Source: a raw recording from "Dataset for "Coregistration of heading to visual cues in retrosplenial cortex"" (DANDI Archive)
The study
The authors image calcium activity in retrosplenial cortex of awake, head-fixed mice inside a round, air-floated chamber with visual cues on its wall, asking how this cortex aligns the sense of heading with visual landmarks. Heading changes because a motor turns the chamber, the mouse moves it with its paws, or the mouse itself is turned.

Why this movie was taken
It is one of many recordings, not chosen for what it shows and possibly uneventful. Here a motor turns wall and floor around female mouse SKKS124 (first rotation block, lit according to the protocol). Excitatory neurons express GCaMP6s (Slc17a7-Cre); brightening reports calcium rises from firing. One panel: two-photon fluorescence, 1.09 µm per pixel (field about 520 µm). The clip is an excerpt of raw frames 473-1072 of 7550: 150 frames, 4 averaged per frame, 0.4 s apart, 0-59.6 s (timed at 10 raw frames/s as in the paper; the file states about 20). The chamber is already turning at 0 s, at about 21 degrees/s with heading values falling; full turns end at 16.9, 34.1 and 51.1 s. Cue positions are not recorded. Sideways motion was corrected, focus shifts remain; light smoothing, fixed contrast, no bleaching correction. The picture may be rotated or mirrored.

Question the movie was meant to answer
Does the activity of individual retrosplenial neurons vary with heading relative to the chamber as it turns, and does any pattern repeat from turn to turn?

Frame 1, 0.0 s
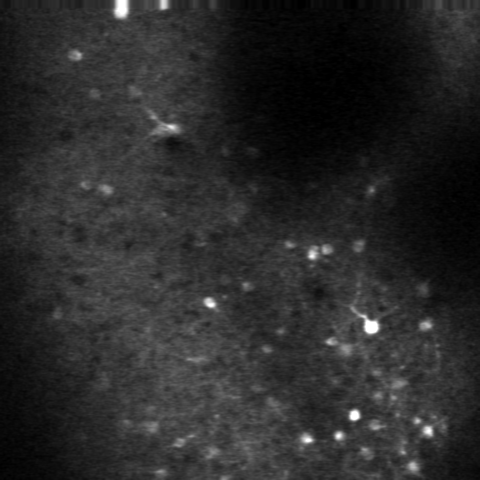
Excitatory neurons of the retrosplenial cortex sit here in a mesh of labelled dendrites and axons, and their GCaMP6s reports the calcium that enters when they fire. In other work, this cortex receives head-direction signals from the anterior thalamus and visual input from visual areas, so it can tie an internal compass to landmarks. Here the head is fixed while wall and floor turn around it: the visual scene and the floor underfoot move, but the vestibular organs sense no head rotation. A cell tuned to heading relative to the chamber should brighten at the same heading on each turn, about every 17 s; a cell driven by arousal or movement need not.

At this moment the chamber is already turning, and the population looks sparsely bright. A few somata stand out, most in one half of the field, including one saturated neuron whose proximal dendrites are also filled with signal. One frame cannot separate recent firing from high resting calcium or strong indicator expression. Many other neurons are probably present but too dim to see, and small dark spots in the neuropil may be unlabelled or quiet cell bodies, or vessels. The large dark regions are probably shadows of surface veins, so cells there are poorly sampled.

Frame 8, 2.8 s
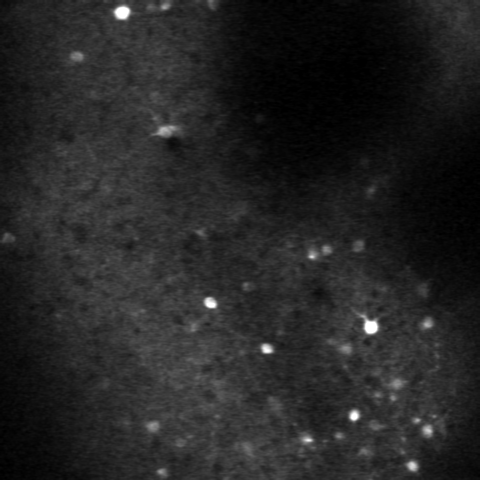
One excitatory neuron, about 115 µm from the saturated cell, has become active. Its soma is dim through 0.8 s, brighter by 1.2-1.6 s and strong by 2.4-2.8 s, at roughly three times its starting signal. This sustained climb is best explained by a train of spikes, since calcium from successive spikes adds up faster than GCaMP6s signal decays. The brain is also settling after a movement, though: one bright soma about 80 µm away dims at 1.2-1.6 s and recovers alongside the rise, but only to its earlier level. The chamber turned about 60 degrees meanwhile, so a heading-tuned cell should fire again at about 18-20 s; one rise cannot separate tuning from chance or arousal.

Several other somata fade, including a pair in the sparser half and one beside the saturated neuron, possibly as calcium is cleared after earlier firing. The smoothest is a soma in the far part of the sparser half, which brightens by 0.4-0.8 s and then fades, much as GCaMP6s does after a burst. A small focus shift is an alternative for the rest, because the saturated neuron's visible dendrites change while its soma stays bright. The fading dendrites of the other branched cell are equally ambiguous.

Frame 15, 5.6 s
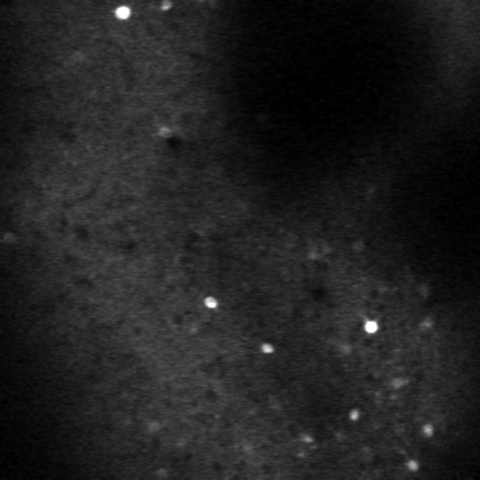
No soma clearly brightens during the next 60 degrees or so of turning. Instead, many labelled neurons lose signal together over nearly 3 s: the small cluster nearest the vein shadow, several dim somata in both halves of the field, and one bright cell about 95 µm from the saturated neuron. In other work, somatic GCaMP6s signal takes a second or more to fall after spiking stops, so firing that has ended could explain a smooth decline like this.

A focus shift probably contributes. Both branched neurons lose their visible dendrites, and a thin, dark, vessel-like streak appears in the neuropil, which calcium clearance would not produce. The widespread dimming is therefore weak evidence of a shared drop in activity, or of heading tuning. The saturated soma cannot show modest changes either way. The neuron that had just become active stays fairly bright, suggesting its calcium remains raised, though continued firing cannot be separated from slow decay.

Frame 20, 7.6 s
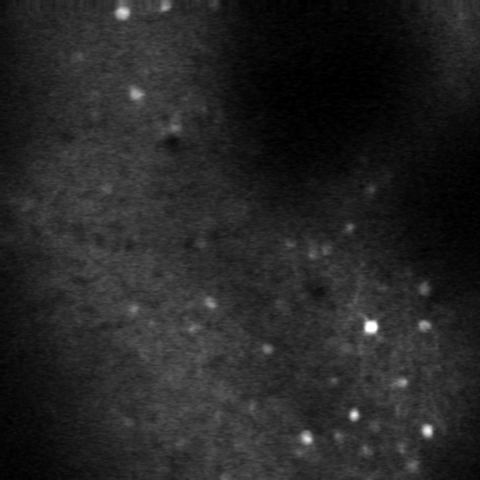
The brain tissue probably shifts in depth between 7.2 and 7.6 s, perhaps because the mouse moved, bringing a different slice of the labelled neurons into focus. Until then, most neurons hold nearly steady through about 35 degrees of turning. Then, within 0.4 s, several bright somata dim sharply, including two on the side of the saturated neuron toward the sparser half, while others brighten and more dendrites come into view. GCaMP6s signal decays too slowly for such falls to be plausible as silencing, so the simultaneous rises are not safe evidence of firing either.

The cluster near the vein shadow and the cell about 95 µm from the saturated neuron, whose dimming I noted at 5.6 s, brighten again in this jump, so that decline now looks mostly like a focus change. One soma in the sparser half may differ: it appears faintly from 6.4 s, before the jump, so some calcium rise is possible. Nothing here tests heading tuning yet.

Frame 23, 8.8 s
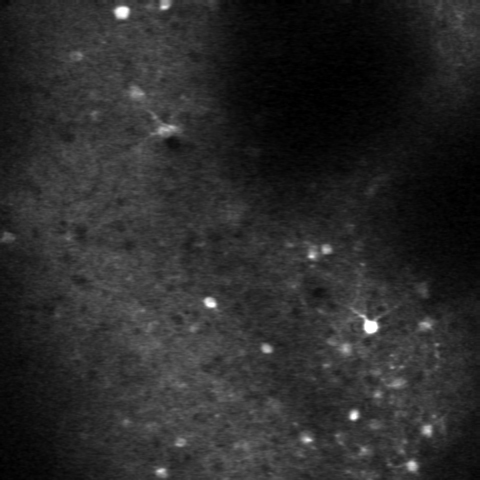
The tissue probably keeps shifting in depth, back toward a plane like the one at the start, so most of this change is a different slice of neurons rather than new firing. Between 8.0 and 8.4 s the saturated neuron regains sharply defined proximal dendrites, and the other branched cell goes from a compact soma to spreading processes. Fine bright puncta, perhaps dendritic or axonal segments, appear in the neuropil near the saturated neuron. Meanwhile several somata fade, including bright ones on the far side of the field from the branched cell.

The two somata toward the sparser half that dimmed at 7.6 s recover, one of them abruptly at 8.4 s, about 170 µm from the saturated neuron. Their recovery together with the dendrites supports the focus reading of that dimming, although a spike burst in the brighter one cannot be excluded. The chamber turned only about 25 degrees, so this says nothing yet about heading tuning.

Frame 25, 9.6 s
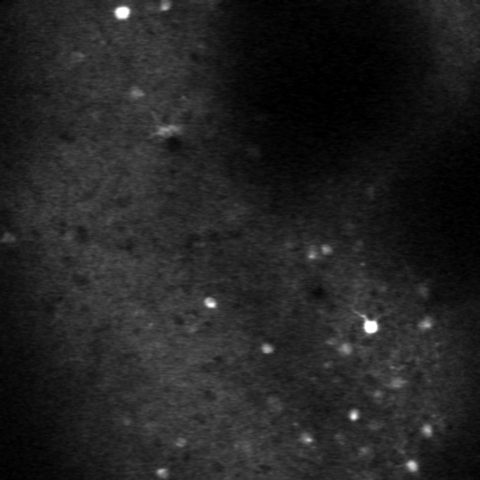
No neuron clearly starts firing during these 17 degrees of turning; signal instead falls across most of the population and the neuropil. The saturated neuron keeps one short stretch of dendrite and loses the other, the second branched cell loses its finer processes, and the bright puncta near the saturated neuron fade, mostly between 9.2 and 9.6 s. The tissue has probably drifted slightly in depth again, since thin processes leave the focal plane before round somata do. The neuropil, which pools signal from many axons and dendrites, also darkens, so a shared calcium decline, perhaps after a burst of arousal or movement, could contribute.

The bright somata mostly hold their places and dim only modestly, including the cell about 170 µm from the saturated neuron that recovered at 8.4 s. Its persistence fits either restored focus or slow GCaMP6s decay after a burst. The first turn is little more than half sampled, so heading tuning remains untested.

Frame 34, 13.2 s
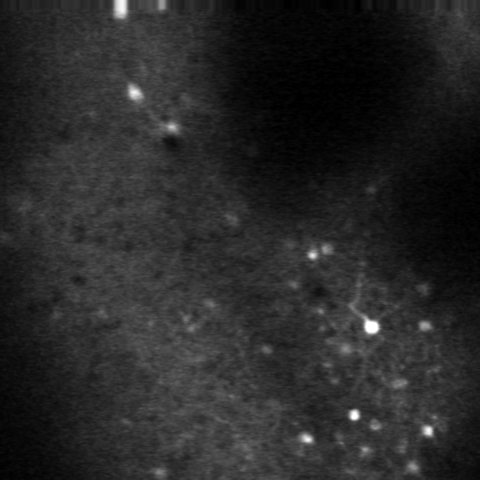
The labelled tissue probably jumps in depth again between 12.0 and 12.8 s, likely because the brain moved. Up to 12.0 s, during about 50 degrees of turning, most neurons hold steady or fade slightly. Then the soma about 170 µm from the saturated neuron almost disappears and its neighbour toward that neuron dims, while the cluster near the vein shadow, the cell about 95 µm away and several others brighten. The saturated neuron regains a long dendrite, and the second branched cell becomes compact. The edge padding left by sideways correction also indicates movement.

Much of this repeats the 7.6 s pattern, so these cells probably sit at different depths; a burst in the 170 µm cell at 8.4 s now seems less likely.

One soma, about 55 µm from the second branched cell, is the best candidate for firing: it is already brighter at 12.0 s, before most of the jump, and strong by 12.8 s. Depth drift could still explain it. If it is heading-tuned, it should brighten again near 29-30 s.

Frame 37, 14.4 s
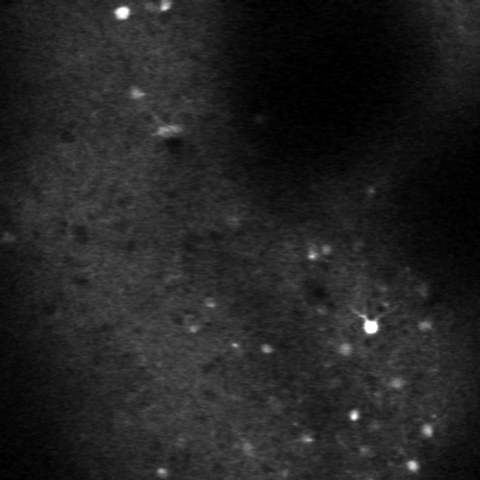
The tissue probably snaps back to its earlier depth between 13.2 and 13.6 s, then drifts slightly. The saturated neuron trades its long dendrite for two short, diverging ones, the second branched cell spreads into processes again, and fine neuropil fibres sharpen, then fade by 14.4 s. This closely repeats the sequence from 7.6 to 9.6 s, about 5 s earlier; a 17 s turn does not predict that spacing, so recurring brain motion, perhaps from the mouse's movements, is likelier than heading. The soma about 170 µm away recovers to less than half its 8.4 s level although the dendrites look alike, so its calcium has probably fallen as well.

My firing candidate 55 µm from the second branched cell loses about 40% of its signal from 12.8 to 13.6 s and over 60% by 14.4 s. That is quick for GCaMP6s but not impossible after firing. The same soma also flared and dimmed in the jump at 8.0 s, so depth still explains it better.

One soma about 160 µm from the saturated neuron, near the field's edge, brightens at 13.6 s and stays bright while the neuropil dims. Firing is possible, though its rise coincides with the jump; if heading-tuned, it should return near 31 s.

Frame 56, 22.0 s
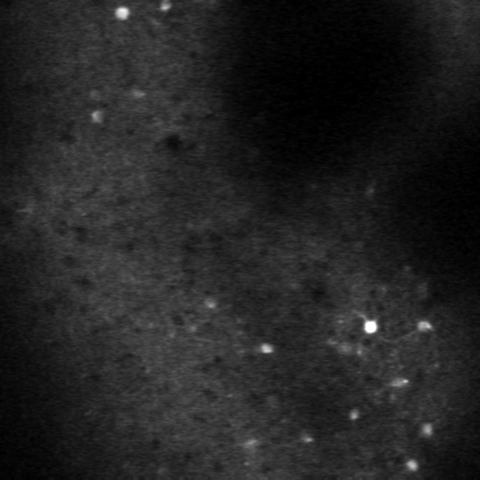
The excitatory neuron about 115 µm from the saturated cell, the one that rose at 1.2-2.8 s, fires again, as heading tuning predicted. Its soma is dim until 16.8 s, brightens from 17.2 s and peaks at 18.8 s at more than twice its earlier level, then declines slowly by 22 s. The rise comes about 16 s after the first and within some 20-30 degrees of the same heading. Depth is a weak explanation, because surrounding neuropil and the saturated soma barely change between 17 and 21 s. Two rises could still coincide by chance; tuning predicts a third near 34-36 s.

A second neuron, about 80 µm from the second branched cell, brightens abruptly at 16.8-17.2 s and then fades smoothly, as after a spike burst. Nothing comparable was visible as the movie began, so it needs another turn to test, near 34 s.

Between 14.4 and about 17 s the tissue probably drifts slowly in depth, with smaller changes later. The second branched cell and the cluster near the vein shadow fade to near invisibility, and the 95 µm cell dims. A neuron about 60 µm from the saturated one gains a bright soma and a long, curved process from 17.2 s, and the soma below it sharpens into an elongated shape by 20.8 s.

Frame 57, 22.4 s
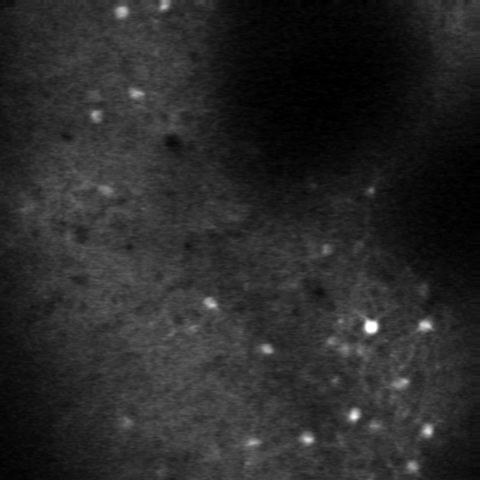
The labelled tissue probably jumps in depth again, ending the slow drift that began at 14.4 s: within 0.4 s, only about 8 degrees of turning, neurons far apart change together. The neuron about 60 µm from the saturated one keeps its bright soma but loses most of its long, curved process, and the elongated soma below it becomes broader and blunter. Fine fibres come into view around them. Calcium entry would not swap one set of processes for another.

Many somata brighten in the same step, including the 95 µm cell, one about 140 µm from the saturated neuron, and one that is probably the 170 µm cell; several faint somata appear in both halves. GCaMP6s can rise this quickly, so a shared burst, for instance with arousal or movement, could contribute. The 95 and 170 µm cells moved oppositely in earlier jumps but now rise together, so this is not a simple repeat of those jumps. A step this widespread is no evidence of heading tuning.

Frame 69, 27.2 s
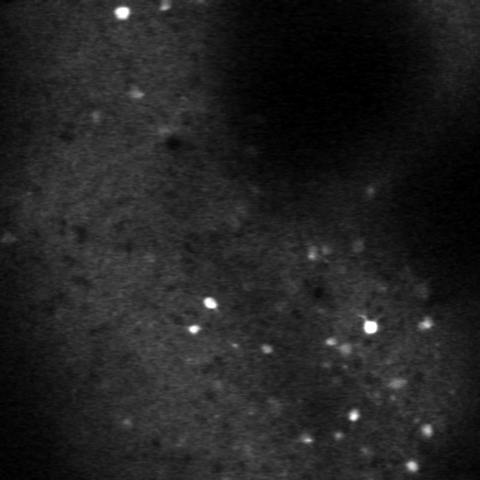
Two neighbouring excitatory neurons in the sparser half give the strongest firing so far. The cell about 190 µm from the saturated neuron is barely detectable at 23.2 s, rises from 23.6 s to a peak by 24.8-25.2 s, and is still strong at 27.2 s, only slightly below its peak. At similar tissue depths in the first turn it stayed dim, so calcium entry, not focus, best explains it, and the plateau implies continued spiking. Its neighbour, the 170 µm cell, climbs more slowly to a plateau by 26.4-27.2 s.

Two somata near the saturated neuron, about 45 and 125 µm away, also brighten sharply at 25.2 s and fade by half within about 1.5 s, a typical burst-and-decay course. The neuropil had already brightened in the 22.4 s jump and stays raised until about 26 s. The four rises are staggered, but movement or arousal shared across the network could have promoted them.

The brain first makes a large depth excursion, deepest at 23.2-23.6 s, when even the saturated soma dims and edge padding marks sideways movement; its forked dendrite returns by 24.8 s. Heading tuning predicts renewed rises near 41-42 s. The 45 and 125 µm cells were also bright at 0.0 s, about half a turn from this heading, which argues against tuning in those two.

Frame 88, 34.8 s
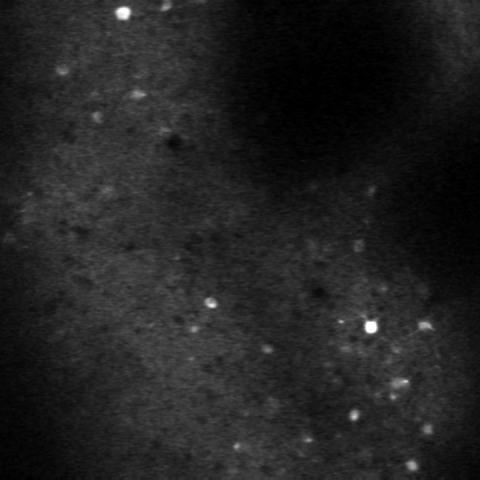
The heading test fails for the 115 µm neuron at the start of the third turn. It brightened near the start of the first two turns, but shows no rise from 34.0 to 34.8 s. The tissue now lies near the plane seen around 20 s, when this cell was more than twice as bright, so depth alone should not hide a response. The neuron about 80 µm from the second branched cell also shows no fresh rise near 34 s.

Both recent firing candidates decline, but unevenly: the 190 µm cell stays fairly bright through 31.2 s, then becomes faint by 33.6-34 s. It remains well above its first-turn level at similar depths for most of that time. That is longer than one short burst should last, so repeated firing fits better, spread over more than half a turn rather than one heading. The soma about 45 µm from the saturated neuron fades smoothly by 31.2 s, as calcium clearance after its burst would produce.

Slow depth drift also acts: the neuron about 60 µm from the saturated one regains its long, curved process at 32.4 s, the elongated soma below it sharpens, and the vein-shadow cluster fades. Two somata appear from about 32 s, one about 195 µm from the saturated neuron and one in the far part of the sparser half; firing or focus could explain them. The 160 µm edge cell shows no renewed rise near 31 s.

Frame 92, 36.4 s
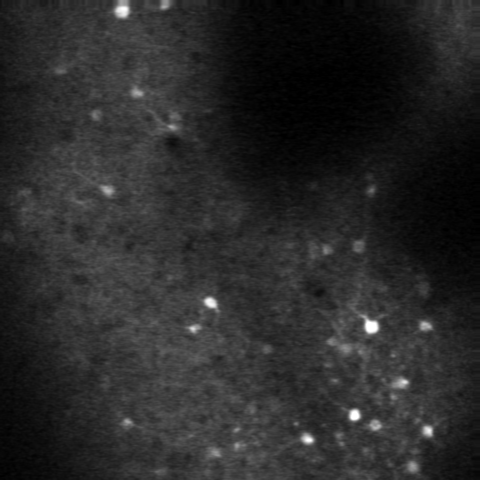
The labelled tissue probably shifts back toward the plane reached at 22.4 s, in only about 34 degrees of turning. The neuron about 60 µm from the saturated one loses its curved process and the elongated soma below it broadens. The saturated neuron's own dendrites lengthen, and the 95 and 140 µm cells brighten with the cluster near the vein shadow, as edge padding marks brain movement at 36.4 s. In that last step, two somata with thin processes appear in the sparser half. This resembles the 22.4 s jump but comes 14 s later, about 65 degrees earlier in the turn, so it suits recurring brain motion better than heading.

The 170 and 190 µm cells start rising by 35.6 s, before most of the jump, so firing is possible. But the 170 µm soma changes from ring-like to filled, as expected if the plane leaves its GCaMP-poor nucleus. Either way, the rise precedes the predicted 41-42 s. The 115 µm neuron passes through the heading of its first two rises without brightening, before the jump can obscure it. It has therefore answered on two of three turns, which weakens tuning without excluding an unreliable or adapting response.

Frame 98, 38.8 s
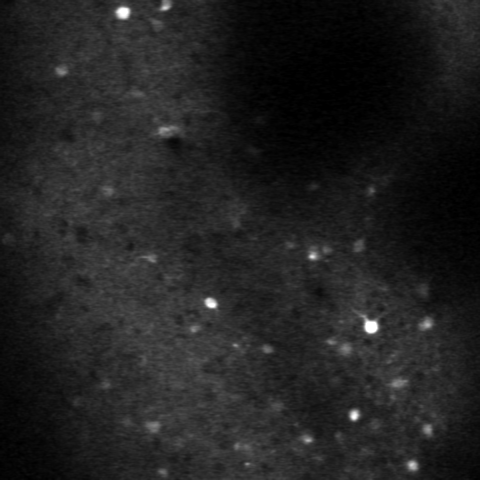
The labelled tissue probably makes its largest depth excursion so far, then returns to nearly the same plane. Between 36.4 and 36.8 s even the saturated neuron dims and loses its dendrites, and the 170 µm cell almost vanishes. Both recover by 38.0 s, a round trip too fast for calcium clearance and renewed firing across cells. The two somata with thin processes in the sparser half peak at 36.8 s, then fade or change shape, so their appearance in the last note was probably the start of this excursion.

One soma in the cluster near the vein shadow may have fired. It brightens at 36.8-37.2 s and stays brighter than at 36.4 s after the saturated neuron's fork returns, then weakens by 38.8 s. The planes are not identical, so depth remains possible; heading tuning predicts a return near 54 s.

The 115 µm neuron stays dim once the plane recovers at 38.0-38.8 s, at about a third of its signal in the comparable part of the first turn. A response hidden inside the excursion should have left slowly decaying calcium, so this turn most likely had none.

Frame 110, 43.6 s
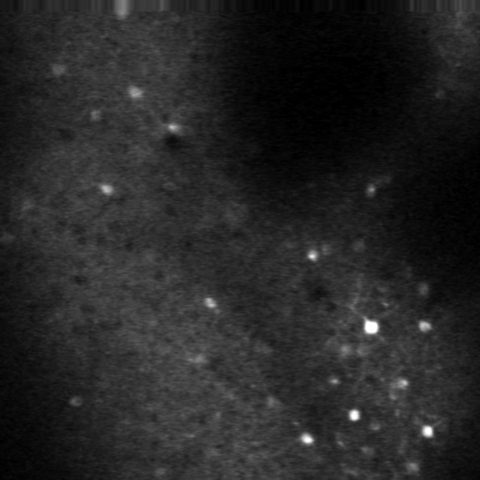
The 170 and 190 µm cells show no rise at the predicted 41-42 s, which weakens heading tuning for both. The 190 µm cell fades by about 41 s and its neighbour stays well below its 38 s level. Until 42 s other somata and the vein-shadow cluster also sink gradually, so slow depth drift remains possible.

Between 42.8 and 43.6 s the brain probably jumps: edge padding appears, the saturated neuron's dendrites extend and branch, fine fibres sharpen, and the 95 and 140 µm cells brighten while the 160 µm edge cell dims. The soma 55 µm from the second branched cell returns with this jump, about 80 degrees before the heading of its 13.2 s appearance, again favouring depth.

A soma in the sparser half, about 90 µm from the second branched cell, doubles its signal at 41.6-42.0 s, before the jump, so some firing is possible. It peaks at 43.2 s, inside the jump, and it also flared in the jumps at 22.8-24 and 36.4-37.2 s, at quite different headings. Depth or movement therefore explains its brightening better than heading; tuning predicts a return near 59-60 s.

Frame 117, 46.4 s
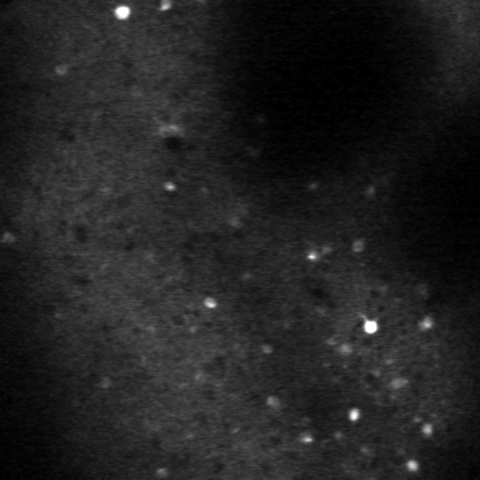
One excitatory neuron, about 60 µm from the second branched cell, has probably fired. It is invisible until 43.6 s, appears at 44.0 s and keeps climbing to a peak at 45.6 s, while tissue movement is already reversing and many other somata dim. It was dim at every similar depth in the first two turns, so focus alone cannot easily account for it. Because it stayed silent at this heading on both earlier turns, heading is not its only drive; a matching return near 61 s would fall after the clip.

The labelled tissue probably moves back through depth during about 60 degrees of turning, repeating the sequence seen around 13-14 s. The saturated neuron trades its long branched dendrite for two short diverging ones at 44.4 s, then keeps one stub. The second branched cell extends a process by 44.0 s, later becoming fainter and more diffuse, while fine fibres sharpen and fade. The soma 55 µm from it disappears as before, and the 160 µm edge cell brightens by 45.6 s. This recurrence ties that cell's brightness to focus more than firing.

The soma 90 µm from the second branched cell is nearly gone by 44.8 s. The fall is only somewhat faster than GCaMP6s clearance, but it accompanies the returning plane, so depth remains the likelier cause.

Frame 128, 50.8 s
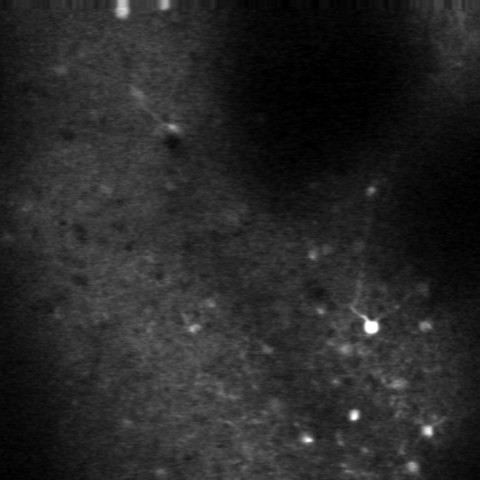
The neuron 60 µm from the second branched cell clears its calcium. Its soma fades smoothly to about a fifth of its 46.4 s signal by 49.2 s, with a decay constant near 2 s, like the burst-and-decay cells at 26-28 s. Drift may contribute, since its neighbours also fade, but this cell had never been bright at such depths before, so firing remains the better account.

The labelled tissue probably drifts slowly in depth, then makes another large excursion and partly returns. From 46.4 to 49.2 s, about 60 degrees of turning, the vein-shadow cluster, the second branched cell and several somata fade while the saturated neuron's dendrite shrinks. By 50.0 s even the saturated soma dims and loses its dendrite, and rounded somata appear in both halves. By 50.8 s it regains a forked dendrite, and fine fibres sharpen around it. This resembles the 36.8-38.0 s excursion but comes about 80 degrees short of a full turn later, favouring recurring brain motion over heading.

The 190 µm cell brightens with a thin process at 50.8 s, nearly half a turn from its 24.8 s heading and far more weakly, so its rise supports focus change, not tuning.

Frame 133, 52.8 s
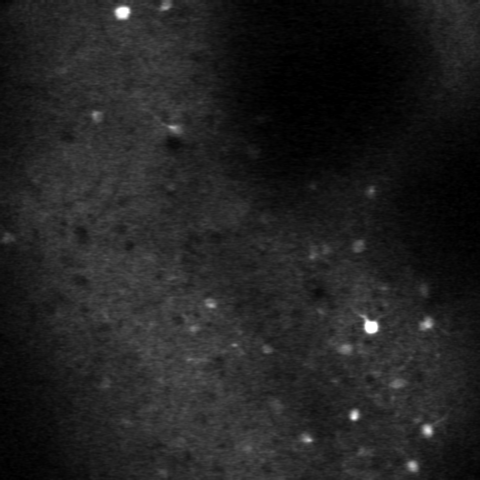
The neuron about 80 µm from the second branched cell, which brightened as the second turn began, brightens again as the fourth begins. It is near background at 51.2-51.6 s and four times brighter by 52.4 s, within about 20 degrees of the heading of its 17 s rise. The tissue plane is nearly steady from 51.6 to 52.4 s, so firing is likely, though weaker than before. It did not respond at the start of the third turn, and nothing was visible at the start of the first, so this is at best an unreliable heading response.

The labelled tissue has probably settled back through depth over about 42 degrees of turning. The saturated neuron's long dendrite shortens to a stub, and nearby fine fibres sharpen, then fade by 52.8 s, much as around 14 and 46 s. Most of the change comes before 51.6 s, when the 170 µm cell brightens while the 190 µm cell slowly fades and loses its process, so these two probably lie at different depths. The neuron 60 µm from the saturated one brightens by 52.0 s.

One soma at the vein-shadow cluster's edge rises from about 51.2 to 52.4 s. Firing is possible, but its increasingly ring-like outline suggests it is coming into focus.

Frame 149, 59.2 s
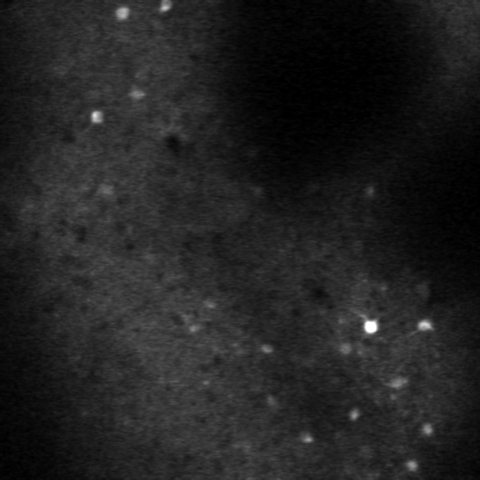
The neuron about 80 µm from the second branched cell fires most strongly now: its signal more than doubles from 57.2 to 58.0 s and is still high at 59.2 s. A thin process lights up beside its soma, as it did faintly at 17.2 s. The tissue shifts slightly too, sharpening the curved process of the neuron 60 µm from the saturated one, but at similar depths near 32-33 s the 80 µm cell was less than half as bright. This rise comes about 120 degrees after its rise at 52 s, so the cell is not tied to one heading.

The separate soma 90 µm from the second branched cell, expected back near 59-60 s, brightens only slightly at 57.6 s, giving its predicted return little support so far.

The 115 µm neuron brightens modestly at 54.4 s, by about half, within some 50 degrees of the heading of its first two rises. Its heading-matched record is thus two clear responses, one absent and one weak, which is suggestive but short of reliable tuning. The tissue drifts toward the plane seen near 20 and 33 s, as the vein-shadow cluster and second branched cell fade by 54.0-56.0 s, so the cluster misses its predicted 54 s return. Across these turns, no neuron shows a heading response repeated on every turn.

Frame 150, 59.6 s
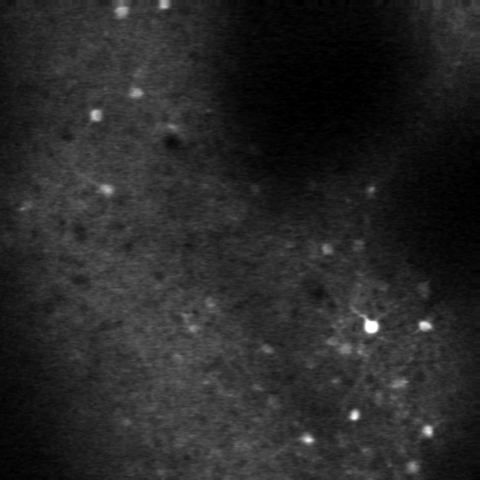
The labelled tissue probably jumps in depth once more, ending the slow drift that preceded it. Within 0.4 s, about 8 degrees of turning, part of the vein-shadow cluster reappears and the 95 and 140 µm cells brighten, while the 160 µm edge cell dims. The saturated neuron's dendrite lengthens as the neuron 60 µm away loses much of its process, and edge padding marks brain movement. GCaMP6s can rise this fast, so some firing could contribute, but calcium alone would not exchange visible processes this way.

The soma 90 µm from the second branched cell doubles in this same step, close to its predicted 59-60 s. The match is weak evidence of heading tuning, because a similar jump accompanied its 43.2 s peak roughly one turn earlier, and it also flared in the 22.4-24 and 36.4-37.2 s jumps at other headings. Movement, or the depth it brings into view, follows this cell better than heading does. The 80 µm neuron, by contrast, only dims slightly, as expected if its calcium is still clearing after firing. One last jump does not change the outcome: heading tuning is neither shown nor excluded.

